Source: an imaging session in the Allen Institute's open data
# A visual cortex neuron that goes quiet while its synapses get busier

When a large drifting grating appears in front of this mouse, more glutamate arrives on the dendrites of one neuron in its visual cortex. Yet within half a second the neuron's firing falls to a third of its usual rate. When the grating vanishes, the glutamate drops to its low point, and that is when the neuron is most likely to fire.

At other times the cell behaves as expected, tending to fire when its excitatory input surges. So something other than the excitation seen here makes it fire about six times as often just after a grating as during one. The likeliest cause is inhibition, which this recording cannot see. What it can see, unusually, is both the output of a single cell and the input at more than a hundred of its synapses, for an hour.

## The cell and the experiment

The neuron lies 128 µm deep in primary visual cortex, in upper layer 2/3, and its spiny dendrites suggest a pyramidal cell. Such cells collect thousands of excitatory synapses in two territories. Basal dendrites, around the cell body, hear mostly from layer 4 and from neighbouring cells. The apical tuft, just under the brain's surface, also receives feedback from other cortical areas and input from the thalamus.

This cell carried two fluorescent sensors. A green one, iGluSnFR4f, flashes when glutamate lands on the membrane and switches off in about 26 ms (Aggarwal and colleagues, Nature Methods 2025). It reports what the incoming axons release, but not how strongly the cell responds. A red one, RCaMP3, reports calcium that enters when the cell fires.

A fast two-photon microscope followed two depths at once, at about 120 to 145 frames per second. It resolved 137 release sites, each one synapse or a few close neighbours: 32 in the tuft, 21 µm deep, and 105 on basal dendrites, mostly along a single forked branch. The cell body produced 503 calcium transients, about 8 per minute. I call these firing events; each may be one spike or a burst, and some single spikes were probably missed.

The mouse, a 17-week-old male, was awake on a running disc with no task. It saw full-screen, full-contrast gratings drifting in eight directions, 20 times each, for two seconds with one second of grey between, and occasional blank trials. It also saw three kinds of movie, five times each: clips from the film Touch of Evil, shuffled versions of those clips, and "zebra noise", a synthetic pattern of shifting stripes. All measurements below come from this one cell in one session.

## 1. Gratings raise the input and lower the output

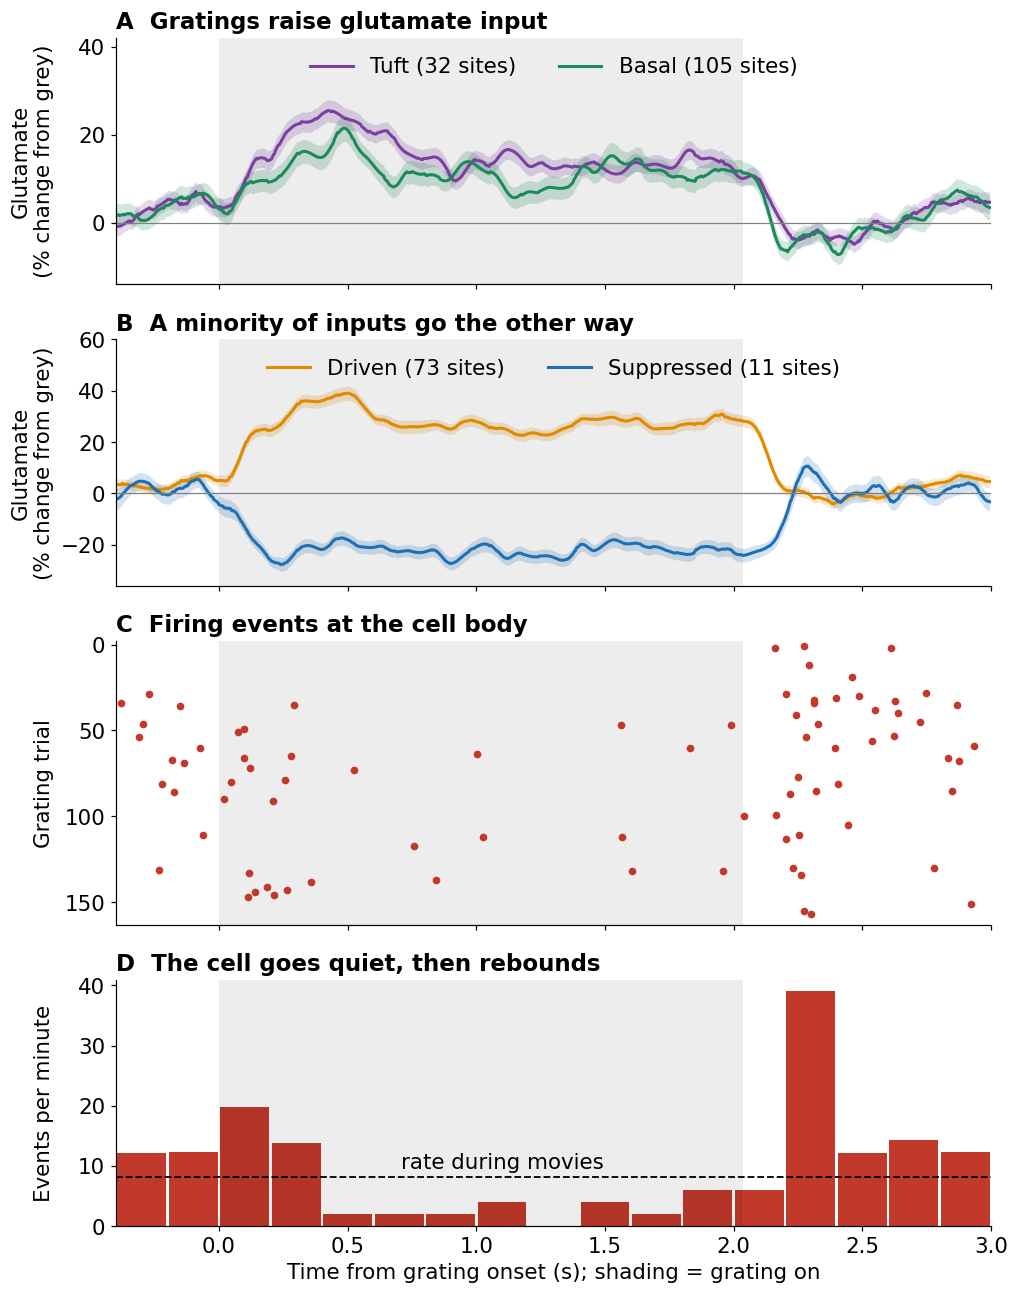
Gratings raised glutamate by 15% in the tuft and 12% on the basal dendrites, relative to the preceding grey. Against the longer grey of blank trials, the overall rise was 7%. Of the 137 sites, 73 were reliably driven, by a median of 23%.

The cell body kept firing for the first third of a second and then went quiet. For the rest of the grating it produced 2.8 events per minute (5.5 over the whole two seconds), against 8.2 during movies and 9.5 during blanks. In the grey second afterwards it produced 17.2. The counts are small, 12 events in the quiet stretch and 40 after it, but the difference had the same sign in 17 of 20 blocks of trials. No direction of motion brought the cell up to a sustained response.

Running and image disturbance do not explain this, although lost frames were five times as common just after gratings and the eyes were not tracked. In 89 trials with a still mouse and an undisturbed image, the rates were 2.4 during the grating and 18.5 after it. The suppression was similar in both halves of the hour, although the rebound weakened from 24 to 11 events per minute. The rebound was never dependable: only 22 of 149 grating offsets drew a prompt event.

Other work shows that large, high-contrast stimuli suppress most neurons in mouse visual cortex relative to smaller ones (Ayaz and colleagues, Current Biology 2013). This cell may be a strong case of such surround suppression, pushed below its resting rate, though that rate comes from only a minute of blanks. No small gratings were shown to test the idea.

## 2. A few inputs are suppressed too, and they recover just before the cell fires

Eleven sites, 8% of the total, received less glutamate during gratings. Their median fall was 18% and the largest was 41%. Two lay in the tuft and nine were scattered over the basal dendrites. They are not a product of chance selection: sites picked as suppressed in half the trials fell by 20% in the other half. Ten of the eleven followed the zebra noise, so they are visual inputs that these gratings happen to turn down.

At grating onset the driven sites reached half their response in about 95 ms. Basal sites took 90 ms and tuft sites 110 ms, a difference within the uncertainty. The 21 most clearly driven sites ranged from 55 to 235 ms, but their order did not repeat reliably between halves of the trials.

At grating offset there was a clearer sequence. The driven inputs had fallen halfway by 110 ms. The suppressed inputs had recovered halfway by about 160 ms. The cell's prompt rebound events followed at a median of about 235 ms.

The suppressed sites probably belong to axons of other neurons that behave like this one. The order of events would fit a local circuit in which the visual drive ends, inhibition fades, and the cells it was holding down come back together.

## 3. Firing rides on a brief, widespread surge of glutamate

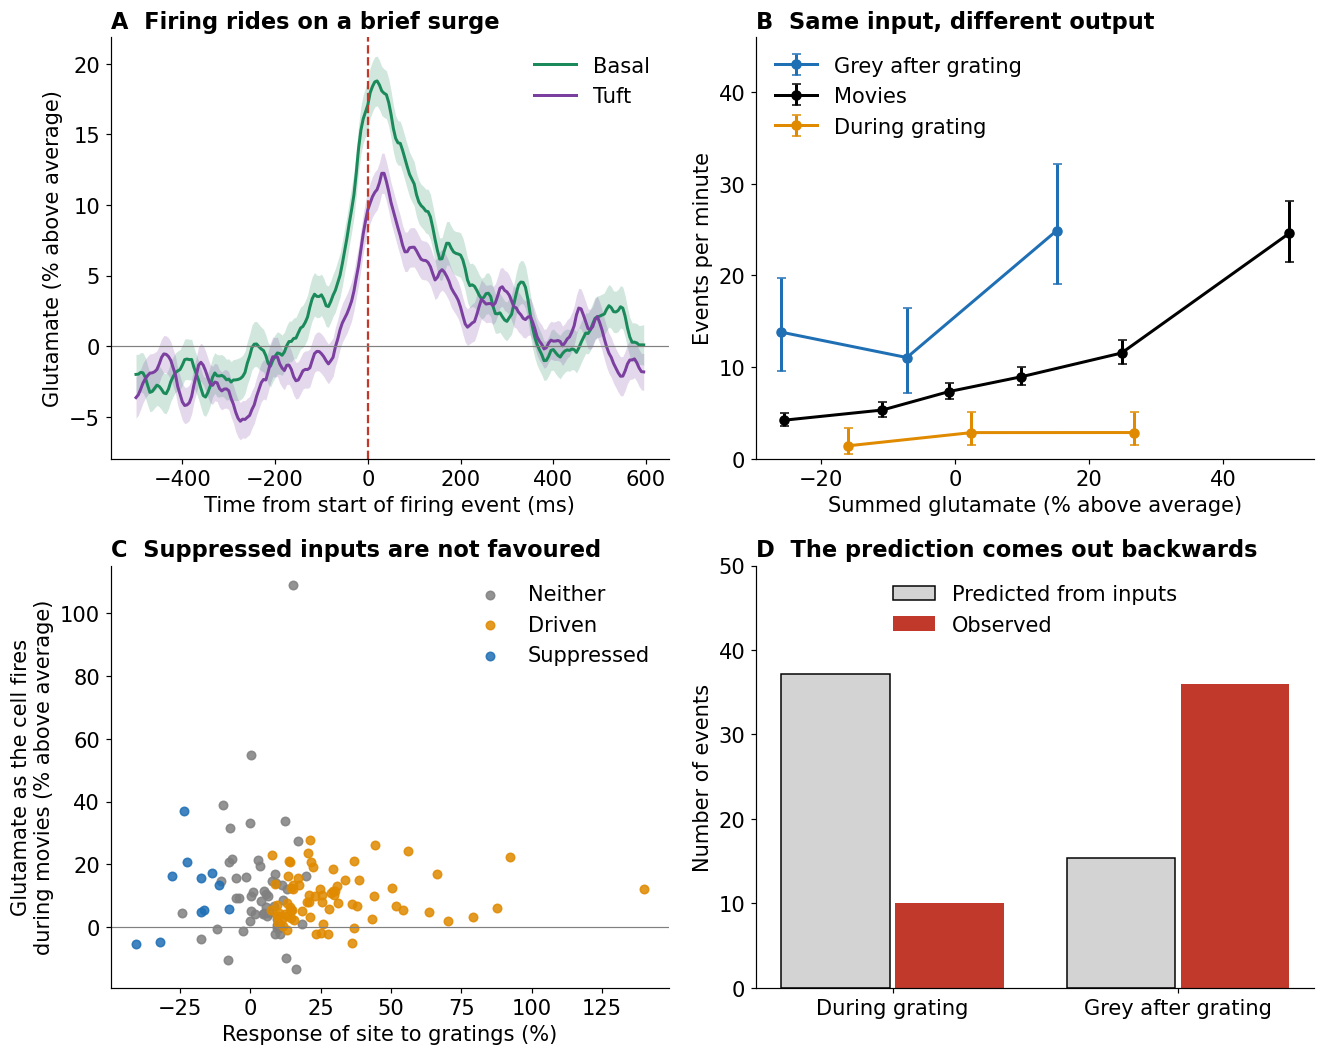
On average, firing came with a surge of glutamate (panel A). On the basal dendrites it peaked 19% above the usual level, passing half height 40 ms before the calcium began to rise and lasting about 175 ms. The tuft surge was smaller, at 12%, and passed half height about 20 ms later. The surge was not calcium light leaking into the glutamate signal, since it began first and was no larger at sites with strong calcium signals.

Many synapses took part. During movies, 45 sites were reliably more active as the cell fired, and none was reliably less active. The cell fired 4 times per minute when summed glutamate was in its lowest fifth, and 25 times per minute when it was in its top twentieth.

Even so, these synapses are a small sample of the cell's input and predict its firing only modestly. About a third of events came when their summed glutamate was below average. On held-out data, the sum ranked a firing moment above a silent one 63% of the time, where chance is 50%. Giving each site its own weight added only a few points.

One basal site, 53 µm from the cell body, stood apart. Its glutamate doubled as the cell fired, while the average site rose by about a tenth. It could belong to a close partner neuron, or even to the cell's own axon; the timing does not settle which. For the rest, the simplest account is that the surrounding network becomes briefly more active and carries this cell over threshold.

## 4. The same measured excitation buys far less firing during a grating

The relation between input and output shifted with the stimulus (panel B above). Summed glutamate during gratings was about the same as during movies, yet the cell fired a third as often. The rule that links the 137 sites to firing during movies predicts 37 events during the gratings and 15 in the grey after them, not far from what a steady movie rate would give. In the same stretches the cell produced 10 and 36 (panel D). Relative to that prediction, output was about eight times higher just after a grating than during one; the counts allow anything from four to twenty.

Two explanations based on excitation alone find no support. First, the cell might listen mainly to its suppressed inputs. But a site's response to gratings said nothing about how closely it accompanied firing during movies (correlation 0.01; panel C), although that is only an indirect guide to a synapse's strength. Nor were the suppressed sites more active after offsets that drew a rebound than after those that did not. Second, gratings might smooth the input and remove the peaks that trigger spikes. But summed glutamate fluctuated as much during gratings as after them, with a standard deviation of about 20% in both.

That leaves something unmeasured, and inhibition is the natural candidate. In other mice, full-screen high-contrast gratings strongly drive somatostatin interneurons, which inhibit pyramidal cells, and suppress the VIP interneurons that normally restrain them (Millman and colleagues, eLife 2020). That study also found outright suppression to be rare among pyramidal cells, so this neuron may be unusual.

My guess is that inhibition overtakes excitation within a few hundred milliseconds and collapses when the grating ends. The cell's own recovery from hyperpolarisation could add to the rebound. Two doubts remain. Most of the cell's dendrites went unseen and could carry powerful suppressed inputs. And the tuft showed no sign of being inhibited: its calcium signal was as high during gratings as during blanks and movies, and dipped only afterwards, although it may include stray light from the glutamate sensor.

## 5. One basal dendrite collects inputs biased towards one orientation

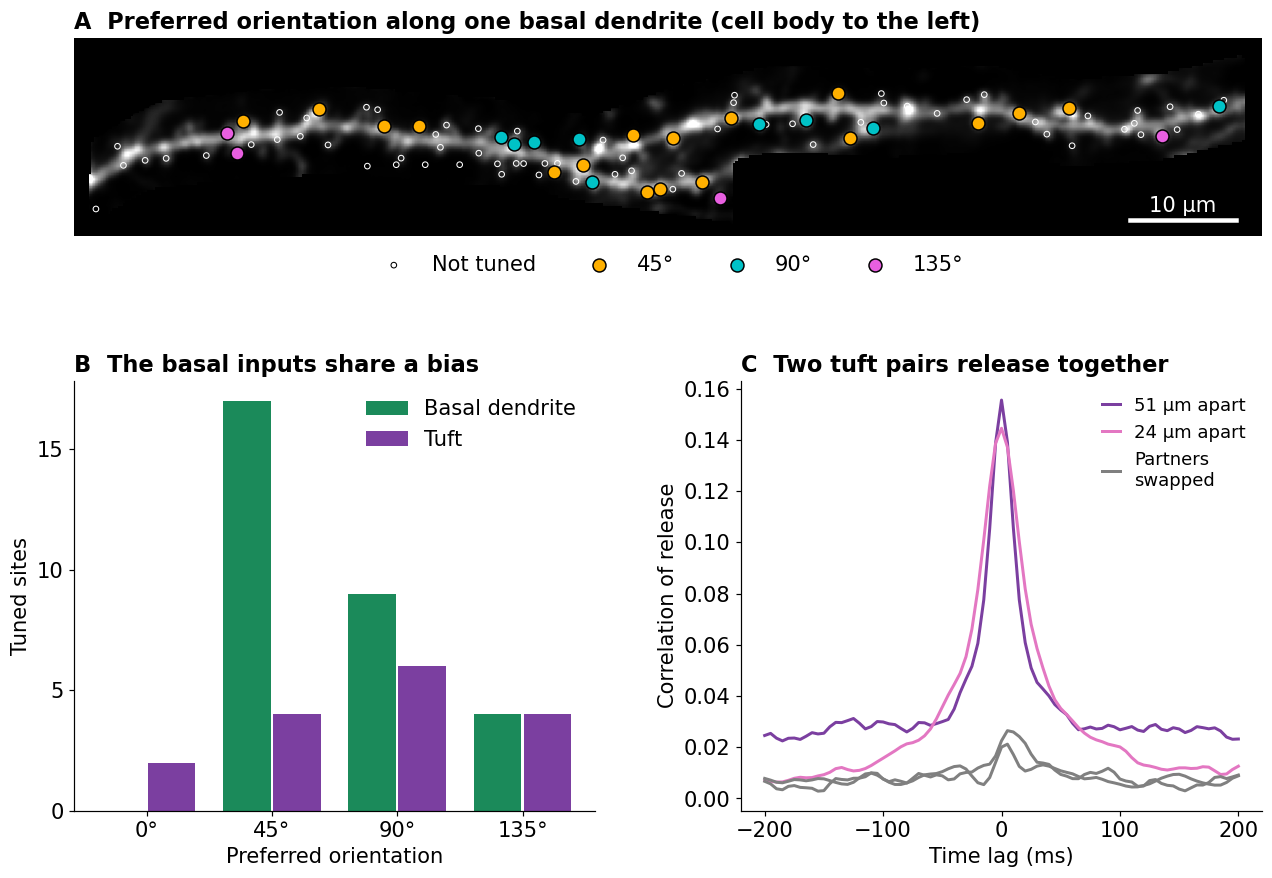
Forty-eight sites were tuned for orientation: half of those in the tuft and 30% of the basal ones. Tuning was mostly modest. The median tuned site signalled 1.35 times as much glutamate at its best orientation as at the perpendicular one, and the sharpest about three times as much. Seventy-four sites also pulsed in time with the grating's two cycles per second, each at its own phase, as expected of axons that respond to light or dark at a particular place.

One forked basal dendrite carried 94 sites, from 16 to 123 µm from the cell body. Of its 30 tuned sites, 17 preferred orientations near 45°, nine near 90°, four near 135° and none near 0° (p = 0.0002 against an even spread). The dendrite's summed input rose 17% at 45° and 6% at 135°. Its overall preference was 61° in the first half of the session and 58° in the second.

The tuft's 16 tuned sites had no detectable common preference, and its summed input was, if anything, strongest at 135°. Nor did the 11 sites on other basal pieces share the bias. It may therefore belong to this dendrite alone.

Within the dendrite, neighbours were not especially alike. Responses to zebra noise correlated at 0.08 for sites 2 to 5 µm apart, and also at 0.08 for sites more than 50 µm apart. Orientation preferences differed by 31° and 43° at those distances, a gap that could be chance. Sites closer than 2 µm were more similar, but their light can mix.

A plausible origin is that the dendrite has kept synapses from a similarly tuned group of neurons, without sorting them into small clusters. Its favoured gratings drew no extra firing from the cell. But this is one dendrite among several, and the cell fired too rarely during gratings to reveal any preference of its own.

## 6. Two axons each appear to contact the tuft twice

Most distant synapses released almost independently. Two pairs in the tuft were exceptions (panel C above). Their members lay 51 and 24 µm apart on separate pieces of dendrite, yet released together with no measurable lag. The correlation peaked at about 0.15, in peaks only 25 and 45 ms wide. No other distant pair was more than about half as strongly correlated.

The members of each pair also carried nearly the same visual message. Allowing for trial-to-trial variability, their responses to zebra noise correlated at 0.90 and 0.76. The stimulus did not create the synchrony, however, because it largely vanished when one site was compared with its partner on a different showing of the same movie.

Movement is an unlikely cause, since the synchrony was just as strong when the mouse was still. The anatomy supplies a second control. One member of each pair sat on the same piece of dendrite, just 2 µm from the other. Shaking should affect both, yet swapping the partners dropped the correlation below 0.03.

Each pair is probably one axon making two synapses, with the correlation held down by failures of release and by measurement noise. Electron microscopy finds that 11% of connections between layer 2/3 pyramidal cells use more than one synapse, and that double contacts lie a median of 46.5 µm apart (Dorkenwald and colleagues, eLife 2022). The axons here were not traced, so two tightly synchronised neurons remain possible.

## 7. Nearly every input is visual, but few are dependable

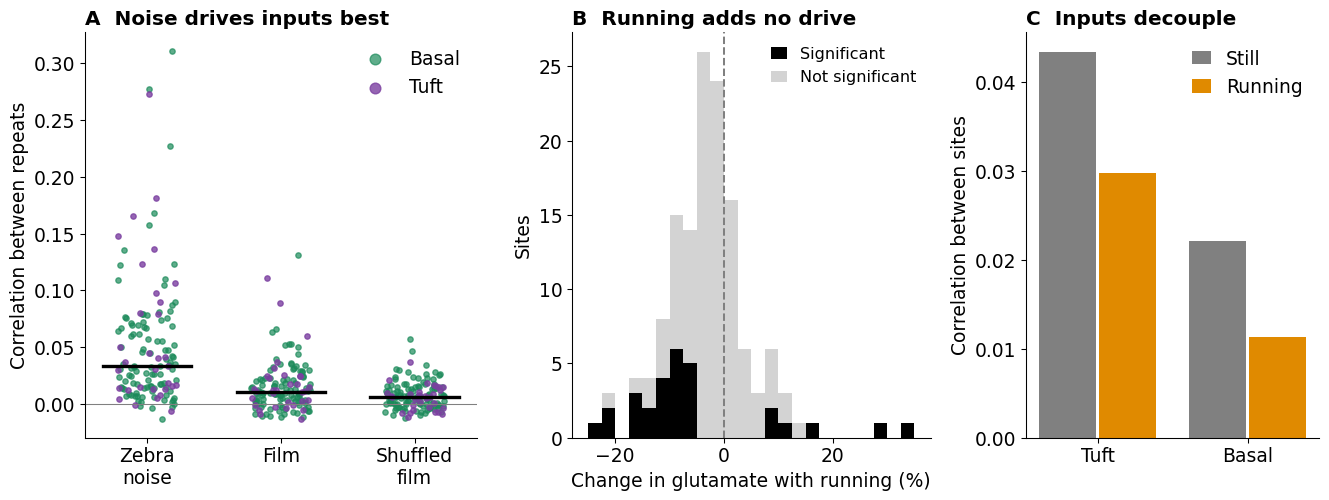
Zebra noise drew a repeatable response from 115 of the 137 sites, in equal proportion in the tuft and the basal dendrites. For matched three-minute stretches, 106 sites followed the noise, 46 followed the film and 18 followed the shuffled film. The tuft, despite its reputation as a receiver of feedback, tracked the screen as well as the basal dendrites did.

Repeatable does not mean precise. Measured in tenths of a second, the median site correlated with itself across showings at only 0.03 for noise and 0.01 for film. The best reached about 0.3. Measurement noise lowers these figures, as do unreliable release and ongoing activity unrelated to the screen.

The cell fired about 8 times per minute under all three kinds of movie; what changed was the timing. During noise, its events recurred at the same moment across showings 2.4 times as often as chance. During film they did not clearly beat chance, although the calcium signal as a whole was weakly repeatable. The noise probably works best because it keeps sweeping strong edges across every receptive field.

Thirteen sites, 9%, responded to nothing shown. Twelve were basal, and these were about half as bright as the responsive basal sites. They may simply be poorly measured, so they are weak evidence for non-visual input.

## 8. Running makes the inputs more independent without adding drive

The mouse ran for 15% of the session. Running usually strengthens responses in visual cortex, but this cell showed no detectable gain. Allowing for stimulus and slow drift, summed glutamate was about 3% lower during running, a change no larger than the shifts in resting brightness. About twenty sites fell and six rose, the strongest by 34%. Firing was 6.7 events per minute during movement and 8.6 at rest, not a reliable difference.

What changed was coordination. The average correlation between basal sites halved, from 0.022 to 0.011, and in the tuft it fell from 0.043 to 0.030. A similar drop appeared within zebra noise alone. This fits the familiar loss of slow, shared fluctuations when cortex becomes aroused, seen here from the receiving end. Extra image noise during running could contribute, and no pupil measurement was available to separate arousal from movement.

## What this cell suggests

This neuron receives broad, mostly visual excitation and tends to fire when many inputs rise together for a tenth of a second or two. Yet the excitation it was seen to receive gives the wrong sign for its response to the most standard stimulus in visual physiology. If these synapses are typical of the cell, and other cells are like it, a map of excitatory synapses shows what a neuron is offered, and the rest of the circuit decides when that becomes firing. Smaller or fainter gratings would test the idea: by recruiting less inhibition, they should let this cell fire, and reveal whether it shares the orientation its long basal dendrite prefers.

